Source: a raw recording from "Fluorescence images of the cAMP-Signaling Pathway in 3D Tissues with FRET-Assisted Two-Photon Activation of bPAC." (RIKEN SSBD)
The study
2pabPAC joins the light-activated adenylyl cyclase bPAC to mTFP1, a two-photon antenna meant to pass energy to bPAC by FRET, so that cAMP production can be aimed at chosen cells. PKA activity is read with the FRET sensor Booster-PKA in MDCK cysts and sensor-transgenic mouse liver.

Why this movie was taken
It is one of several liver control trials with the Y72L mutant, inferred to disable mTFP1; other trials use 2pabPAC or lack it. Hepatocytes (in vivo, inferred) are imaged by two-photon at 1040 nm. Left: sensor brightness. Right: smoothed acceptor/donor ratio over baseline median (channel identity inferred), blue 0.85 to red 1.45 or more; higher means more PKA activity. Three runs of 5 frames, about 30 s apart, each pause marked by one black frame: baseline, 0-121 s; after local two-photon stimulation of 3 cells (per file name), 216-336 s; after whole-field one-photon light (mercury lamp, inferred), 595-716 s. Light is inferred to fall in the unfilmed pauses; doses and target positions are unknown. Mean of 5 z planes 2 µm apart, 0.530 µm/pixel. No motion or bleaching correction; bleaching can shift the ratio slowly.

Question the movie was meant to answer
With the Y72L mutant, does the PKA sensor ratio change after local two-photon or whole-field one-photon light, and if so, where?

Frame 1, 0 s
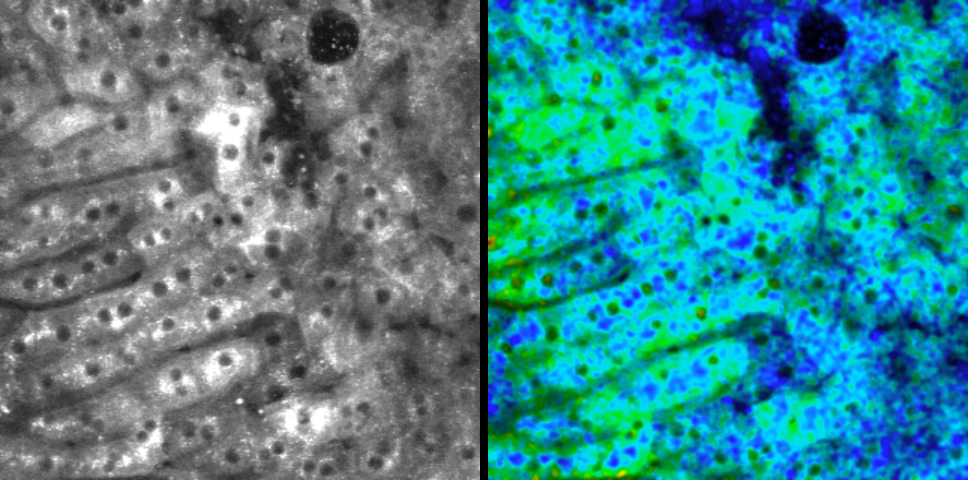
Hepatocytes fill this piece of liver, arranged in plates one or two cells wide. The dark, slender channels between them are probably sinusoids, the capillaries that bring hormones such as glucagon to these cells. In hepatocytes generally, glucagon receptors act through Gs to turn on adenylyl cyclase; the cAMP produced releases PKA's catalytic subunits, which drive glycogen breakdown and gluconeogenesis, while phosphodiesterases remove the cAMP. Light-activated bPAC bypasses the receptor. The Y72L mutation should remove the mTFP1 antenna that feeds bPAC under two-photon light, so local stimulation tests whether bPAC still responds without it, and whole-field one-photon light tests whether bPAC can be driven directly.

Before stimulation, PKA activity sits at a low to middle level with no single cell or cluster standing out as active. The sensor occupies the cytoplasm and is largely absent from the round nuclei, so ratios there rest on little signal. A few hepatocytes carry much more sensor, yet their ratio resembles that of their neighbours, as expected if the ratio corrects for expression. The ratio is modestly higher in the region of well-defined plates; this could be a real PKA difference or uneven background and depth. The fine mottling probably reflects noise and granular autofluorescence, so only a change from this baseline will be informative.

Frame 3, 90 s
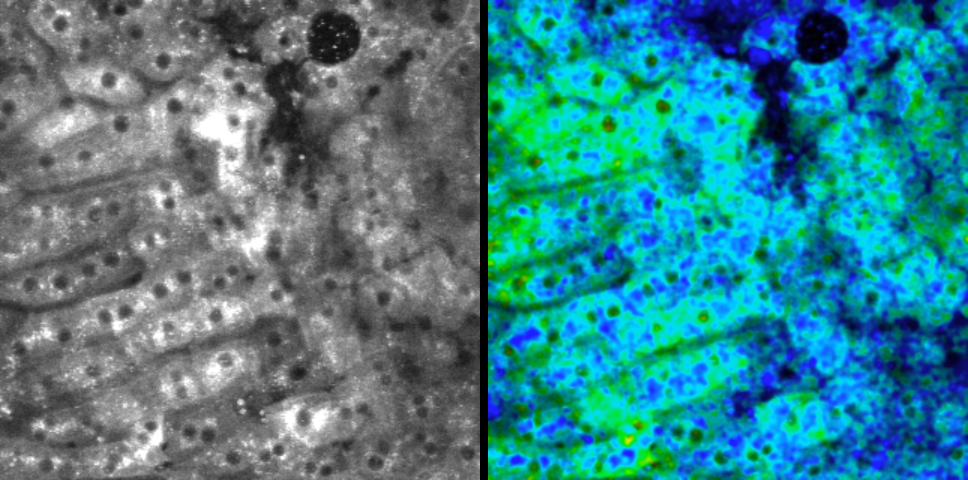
The hepatocytes hold their resting PKA activity. This is the third baseline frame, about 60 s in, and the typical ratio across the tissue has changed by less than 0.01; no cell or plate rises out of its surroundings, and the mottling merely reshuffles. Cyclase and phosphodiesterase activity are therefore probably near balance, with phosphatases offsetting PKA's phosphorylation of the sensor. The repeated 1040 nm scans do not visibly drive cAMP production on their own, although a steady low level of bPAC activity would look the same.

What does change is which layer of tissue is sampled. The change is easiest to see near the large dark channel and the less ordered cells beside it, where some nuclei fade while others appear and the channel's outline shifts; the well-defined plates change almost as much in fine detail but stay within about 0.5 µm sideways. The liver is probably moving slightly in depth, through breathing or slow settling, rather than the cells remodelling this fast. Small ratio patches are thus weak evidence of signalling; a real response should follow cell outlines and persist across frames.

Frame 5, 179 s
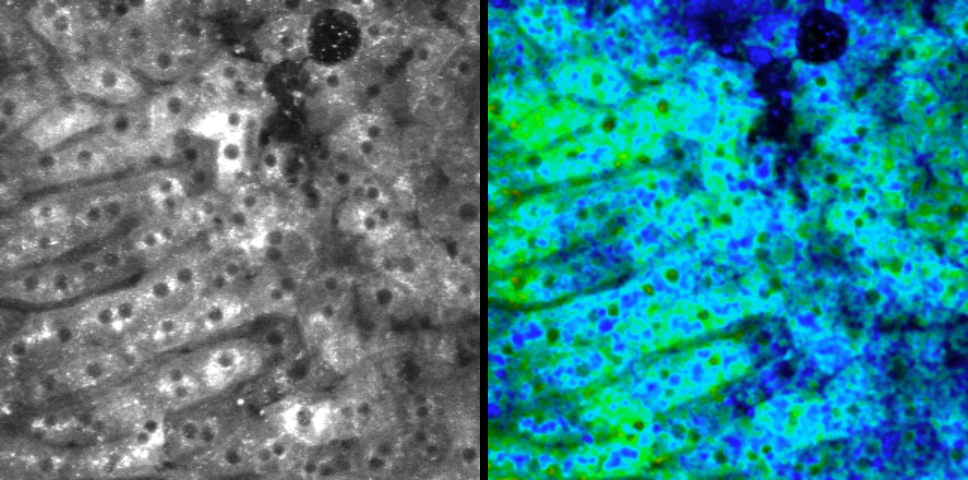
The hepatocytes end the baseline still at resting PKA activity. No light stimulus has been given yet: this is the fifth frame of the first run, with no pause before it, so it falls at about 121 s. The ratio keeps its low-to-middle level and its modest excess in the well-defined plates. The small higher and lower patches neither follow whole cells nor spread between neighbours, so there is no sign of a spontaneous or hormone-like cAMP rise.

The tissue still shifts in depth. Nuclei come into sharper view around the large dark channel and in the less ordered cells, and a probable sinusoid emerges between two plates. The slightly lower ratio beside it therefore probably reflects dimmer, newly sampled tissue rather than PKA switching off. Across the whole baseline, patches about one cell wide wander by no more than about 0.05 in ratio, so local stimulation must produce a cell-shaped rise beyond that.

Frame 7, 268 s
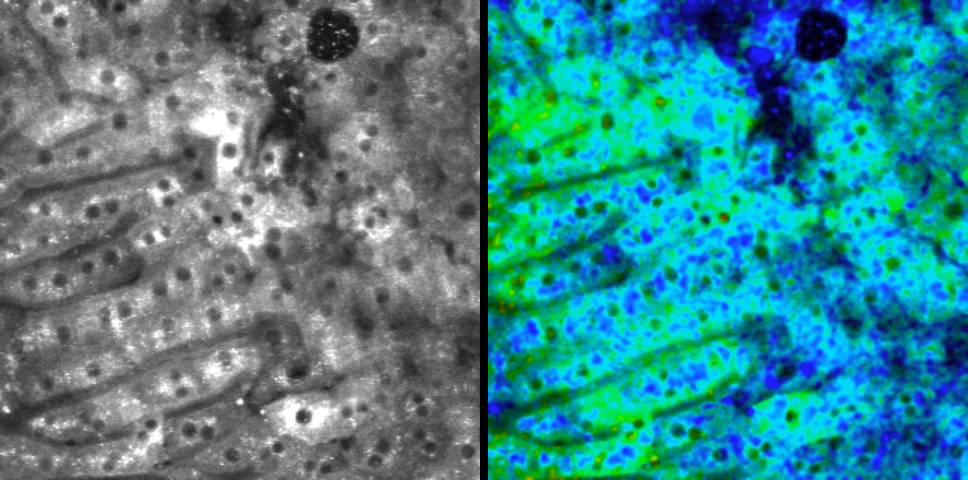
The hepatocytes show no clear PKA response to local two-photon light. This is the first frame after the stimulation pause, so it falls at about 216 s, some 95 s after the previous one. No group of cells rises distinctly from its neighbours, and the ratio keeps its low-to-middle range and its excess in the plates. In two companion trials with intact 2pabPAC, a cluster of hepatocytes around the field centre is already clearly raised in the equivalent frame, by up to about 0.26 and 0.40; here the central cells differ from rest by less than 0.01.

The highest spot fills one nucleus below the sensor-rich cells. Nuclei read slightly high even at rest, where sensor is scarce, so background probably explains it better than nuclear PKA activity. The sensor-rich hepatocyte beyond the lowest plate reads a hair higher, but it also looks sharper, so this is weak evidence.

The tissue has again shifted in depth: sinusoids between the plates are more open or better focused, and a narrow cleft appears beside the dark channel. If light fell on these cells, Y72L bPAC probably made too little cAMP to tip PKA against phosphodiesterases and phosphatases. A delayed rise remains possible in the remaining frames of this run.

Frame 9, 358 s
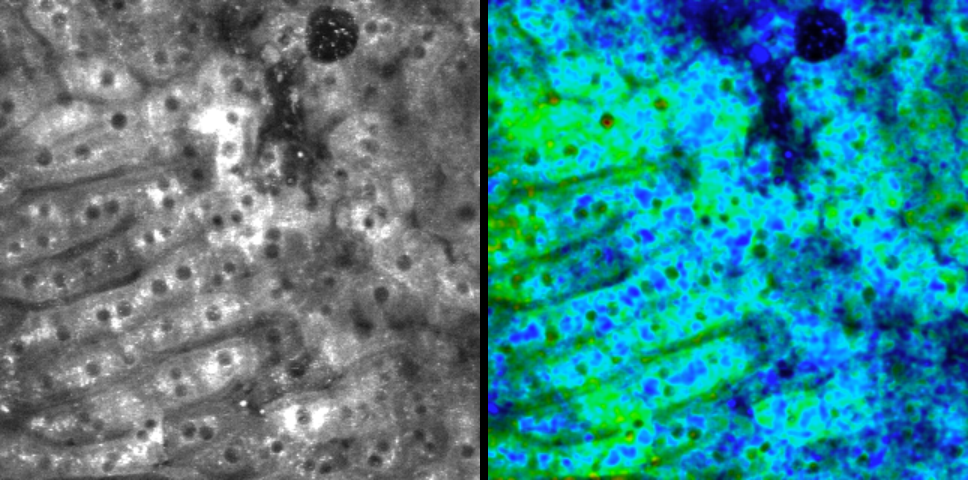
The hepatocytes still show no clear PKA response. This is the third frame after local two-photon stimulation, at about 276 s, a minute after the run began, and no trio of cells has risen and stayed above its neighbours. The two earlier candidates have weakened: the high nucleus below the sensor-rich cells has dropped back while another nucleus in the upper plates now reads high, as scarce sensor over background would allow, and the bright hepatocyte beyond the lowest plate has not climbed further.

In neurons, the cAMP signal from a brief bPAC light pulse halves within about 10 s, whereas PKA activated by a bPAC-derived cyclase takes about 10 minutes to reset (PMC8522238), so even a short cAMP pulse should leave a visible PKA trace by now. In companion liver with intact 2pabPAC, the response is strongest in the first frame and already declining by the third. A delayed rise is therefore becoming less likely. Y72L bPAC probably made too little cAMP to overcome phosphodiesterases, though a missed target would look the same.

The cells just below the sensor-rich pair look slightly high, but they read the same at the end of the baseline, so this is resting variation rather than signalling.

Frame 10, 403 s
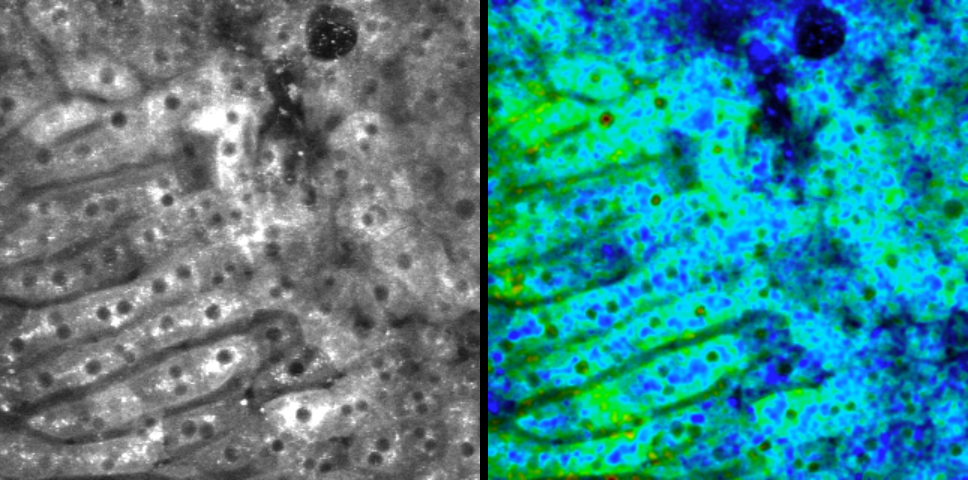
The hepatocytes remain close to resting PKA activity about 90 s into the run after local two-photon stimulation (fourth frame, about 306 s). The central cells and the sensor-rich hepatocyte beyond the lowest plate stay within about 0.01 to 0.02 of rest. One brighter cell in the lowest plate reads about 0.04 higher than at rest, the nearest thing to a cell-sized rise so far. It comes late, creeps up rather than jumping and decaying, and coincides with the largest tissue shift yet, so newly sampled tissue probably explains it better than stimulation. A cAMP burst large enough to activate PKA would probably have shown by now, so any Y72L bPAC activation was weak or brief, or phosphodiesterases cleared its product. A missed target remains possible.

The high nucleus in the upper plates persists, and nuclei in two other plates also read high, in keeping with background biasing the ratio where sensor is scarce. The tissue has slid by nearly 2 µm and changed depth, so plates and sinusoids look sharper and the sensor-rich cells change outline, without a matching PKA change.

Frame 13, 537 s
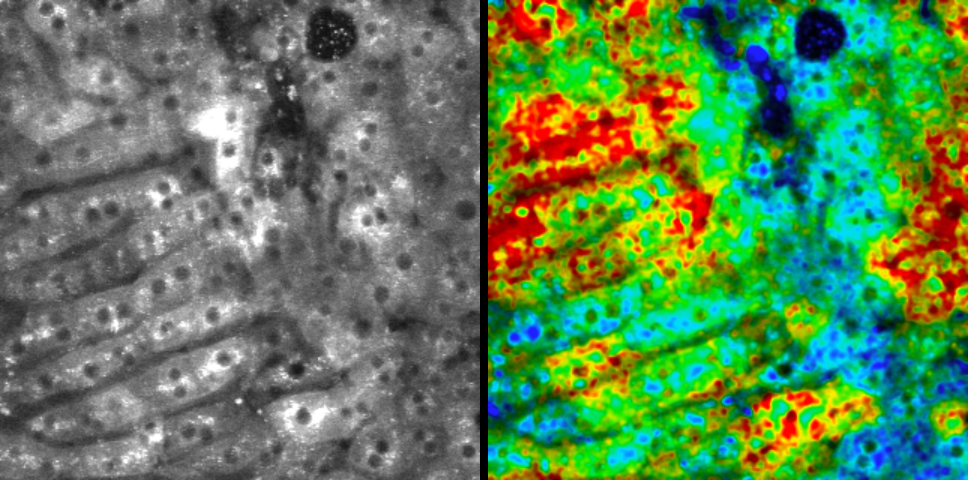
Most hepatocytes have now raised PKA activity, some of them strongly, in a patchwork. This is the first frame after the inferred whole-field one-photon light (about 595 s); the last frame of the two-photon run, at about 336 s, was still at rest, so the rise fell in the unfilmed gap and its speed is unknown. The typical ratio is up from about 0.98 to 1.17, and about three-quarters of the tissue has gained more than 0.1. Liver lacking 2pabPAC gains only about 0.03 to 0.04 after the same step in a companion trial, so bPAC is needed for most of this. Blue light probably excited bPAC's own flavin, bypassing the disabled antenna and making enough cAMP to outpace phosphodiesterases.

The strongest rises, 0.3 or more and partly beyond the display range, fill the upper plates, the corner cells above them, a cluster at the far edge, and the sensor-rich hepatocyte beyond the lowest plate together with adjoining sensor-poorer cells. A lone cell near it responds among quiet neighbours. Cells on the far side of the dark channel gain only about 0.05. Borders fall within about one cell's width, which depth shift or bleaching would not readily produce. The sensor-rich cells beside the channel gain about 0.15, so sensor content does not set the response; uneven bPAC expression probably does, and gap-junction cAMP spread may explain milder rises. The central cells, silent after two-photon light, gain about 0.2. Working bPAC there makes the earlier silence more consistent with antenna loss, though the targeted cells remain unknown.

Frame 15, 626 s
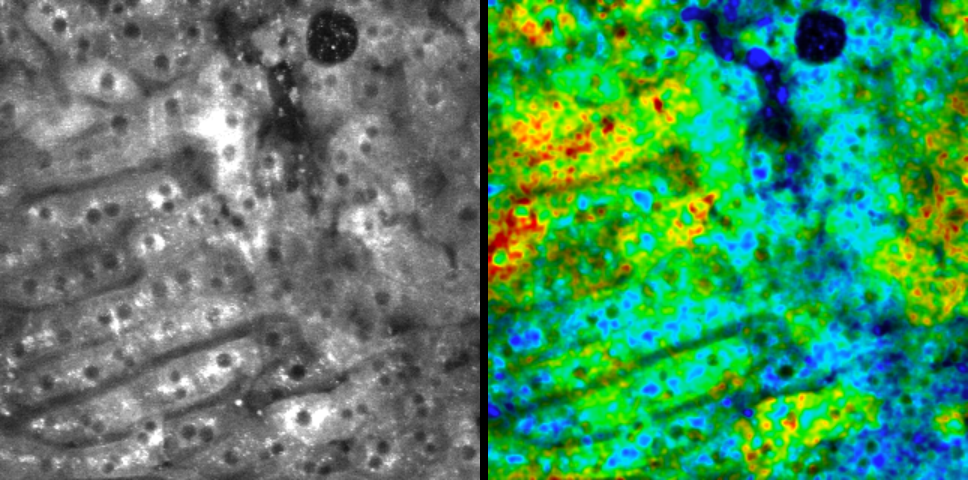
The hepatocytes that responded are now switching PKA back down. This third frame of the run falls at about 655 s, so within roughly a minute the tissue has lost nearly 40% of its rise, falling in stages in the upper plates, the far-edge cluster and the group around the sensor-rich hepatocyte beyond the lowest plate. With the light presumably off, bPAC probably decays to its dark state, phosphodiesterases clear the cAMP, PKA's regulatory subunits recapture the catalytic ones, and phosphatases reset the sensor.

The patch in the lower plates has faded by about half but still stands above its neighbours. The cells at the outer end of the upper plates remain highest, mainly because they started highest: weak and strong responders have kept a similar share of their rise, about 60%. Recovery thus looks proportional, as expected if clearance and dephosphorylation are not overloaded. Cells across the dark channel stay low and do not rise as the others fall, which favours local breakdown over cAMP spreading outward now, though earlier spread remains possible. Their near-stability also argues against a field-wide bleaching drift. The tissue still shifts in depth, but the same cell groups fade in place.

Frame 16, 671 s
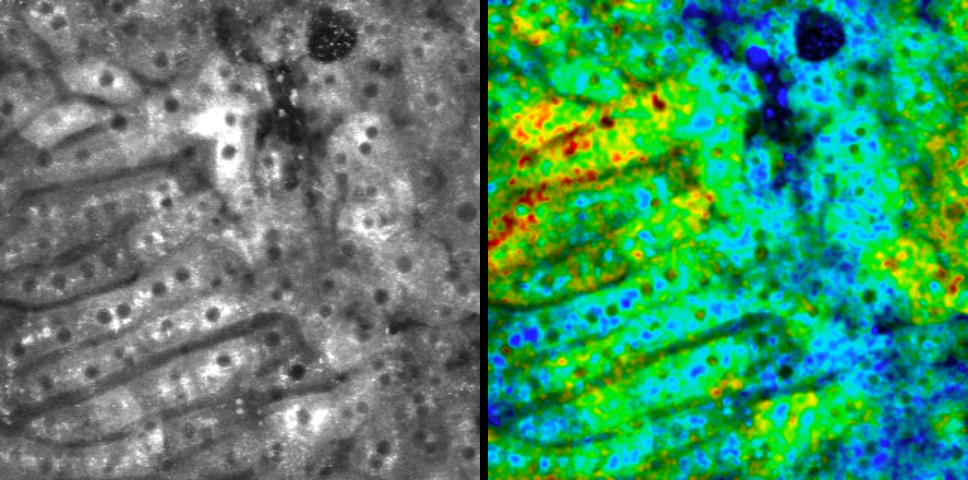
The responding hepatocytes keep lowering PKA activity, and just over half of the average rise remains. About 30 s after the previous frame (roughly 685 s), the group around the sensor-rich hepatocyte beyond the lowest plate has lost most, about half of its rise. Both the upper and the lower cells of the far-edge cluster have fallen again. The upper plates remain highest and seem to pause. Phosphodiesterases and phosphatases are probably still outpacing what bPAC activity remains.

Part of that pause is not signalling: some of the strongest remaining signal in the upper plates runs along newly sharp sinusoid borders, where sensor is scarce and the ratio read high even before stimulation, while the cytoplasm beside them keeps falling slightly. Tissue shift and background therefore exaggerate the lag. The elevation inside the neighbouring sensor-rich cell is more trustworthy. A similarly bright cell just above it had risen only about half as much and is now about 0.09 above rest, so sensor abundance does not predict the response.

Cells across the dark channel hold steady as the responders fall, so a field-wide bleaching drift cannot account for the recovery.

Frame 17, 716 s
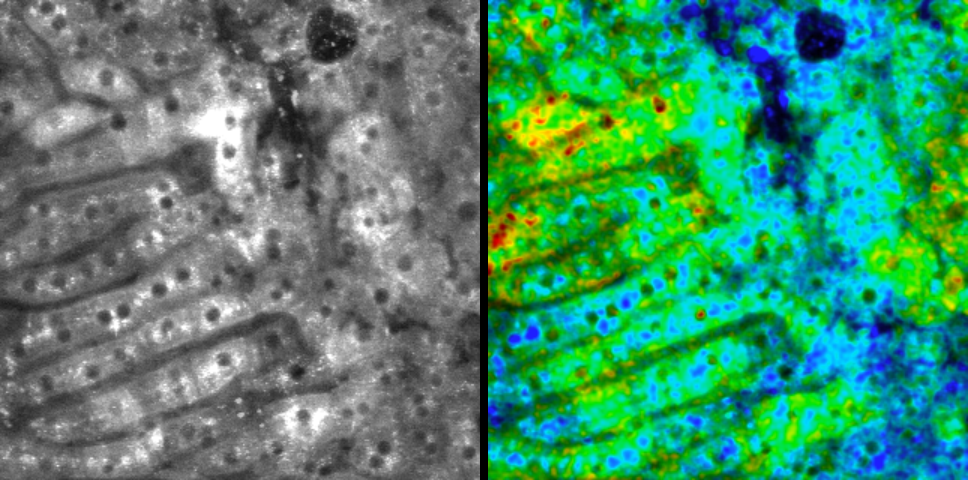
The responding hepatocytes are still lowering PKA activity, and recovery is unfinished when filming ends, about two minutes into this run (roughly 716 s). A little under half of the average rise remains, and weak and strong responders have kept about the same share. The far-edge cluster continues its fall in both its upper and lower cells. The sensor-rich hepatocyte beyond the lowest plate has lost nearly two-thirds of its rise but is still about 0.1 above rest, and its group remains distinguishable from quiet neighbours. The upper plates remain highest; their sinusoid-border signal has weakened, while the sensor-rich cell there stays elevated. Residual cAMP or slow sensor dephosphorylation could explain this tail; in neurons, PKA activated by a bPAC-derived cyclase takes about 10 minutes to reset (PMC8522238).

Cells across the dark channel hold their low ratio, so field-wide bleaching is a poor explanation. The isolated high nucleus in a lower plate is probably background.

Overall, Y72L tissue shows no clear response to local two-photon light, then a patchy, partly reversed PKA rise after inferred one-photon light. This fits bPAC that works without its antenna; the central cells, where companion trials with intact 2pabPAC respond to two-photon light, carry working bPAC here, though the targets in this trial are unknown.

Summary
Hepatocytes set PKA activity by balancing cAMP production against phosphodiesterases, and phosphatases reset the PKA sensor. Light-activated bPAC adds cAMP without needing glucagon receptors. From 0 to 121 s the hepatocytes rested at low-to-middle PKA activity, modestly higher in the well-defined plates, while the tissue shifted slightly in depth. From 216 to 336 s, after local two-photon light, no cell or trio rose convincingly above that baseline.

By 595 s, after inferred whole-field one-photon light, PKA activity was up in most of the tissue (typical ratio about 0.98 to 1.17). It was strongest, 0.3 or more above rest, in the upper plates and corner cells above them, a far-edge cluster, and the sensor-rich hepatocyte beyond the lowest plate with its adjoining cells. Cells across the dark channel gained only about 0.05. The rise itself was not filmed. By 716 s a little under half of the average rise remained, with weak and strong responders keeping about the same share. Phosphodiesterases probably cleared the cAMP as bPAC returned to its dark state, letting phosphatases reset the sensor.

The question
The movie answers this partly. After local two-photon light, the ratio shows no clear change anywhere (216-336 s); the largest cell-sized drift, about 0.04 in one lowest-plate cell, comes late with a tissue shift. In two companion trials with intact 2pabPAC, a central cluster is raised by up to about 0.26 and 0.40 in the first frame. After whole-field light the ratio rises widely but unevenly, strongest at 595 s and still visible at about 655 s and 716 s. The rise has cell-scale borders and fades in place, which depth shift or bleaching would not readily produce. A companion liver without 2pabPAC gains only about 0.03 to 0.04.

This fits bPAC that still works without its mTFP1 antenna. Here the central cells, matching those that respond in the intact trials, are silent after two-photon light yet gain about 0.2 after whole-field light, so they carry working bPAC. Two other Y72L trials show the same order: no clear central response, then a strong rise. It does not prove antenna loss: target positions and dose are unknown, and a small or brief response could be missed.

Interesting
1. Strong and weak responders lie close together, and sensor brightness does not predict response. Uneven bPAC expression is the likeliest cause; cell differences in phosphodiesterase are possible. The patchwork is clear, its cause is not. Staining bPAC in the same cells, then repeating with a phosphodiesterase inhibitor, would test this.

2. Several response borders fall within about one cell's width, and lone cells respond among quiet neighbours, although hepatocytes are joined by gap junctions that can pass cAMP (PMC3887319). Local breakdown may confine cAMP, or spread may be too weak to activate PKA. Confidence is moderate, because spread could have occurred unfilmed. Single-cell activation with a cAMP sensor, with and without a gap-junction blocker, would test this.

3. The upper plates, among the strongest responders, already had a modestly higher ratio at rest. Dark bPAC activity is possible, since bPAC raises resting Booster-PKA signal in neurons (PMC8522238). But a companion liver without 2pabPAC shows an even wider resting gradient, with plates high, so bPAC is not needed for it; background, depth or zonal PKA differences may explain it. Confidence that it reflects bPAC is low. Comparing resting ratios at matched depth, with and without bPAC, would help.

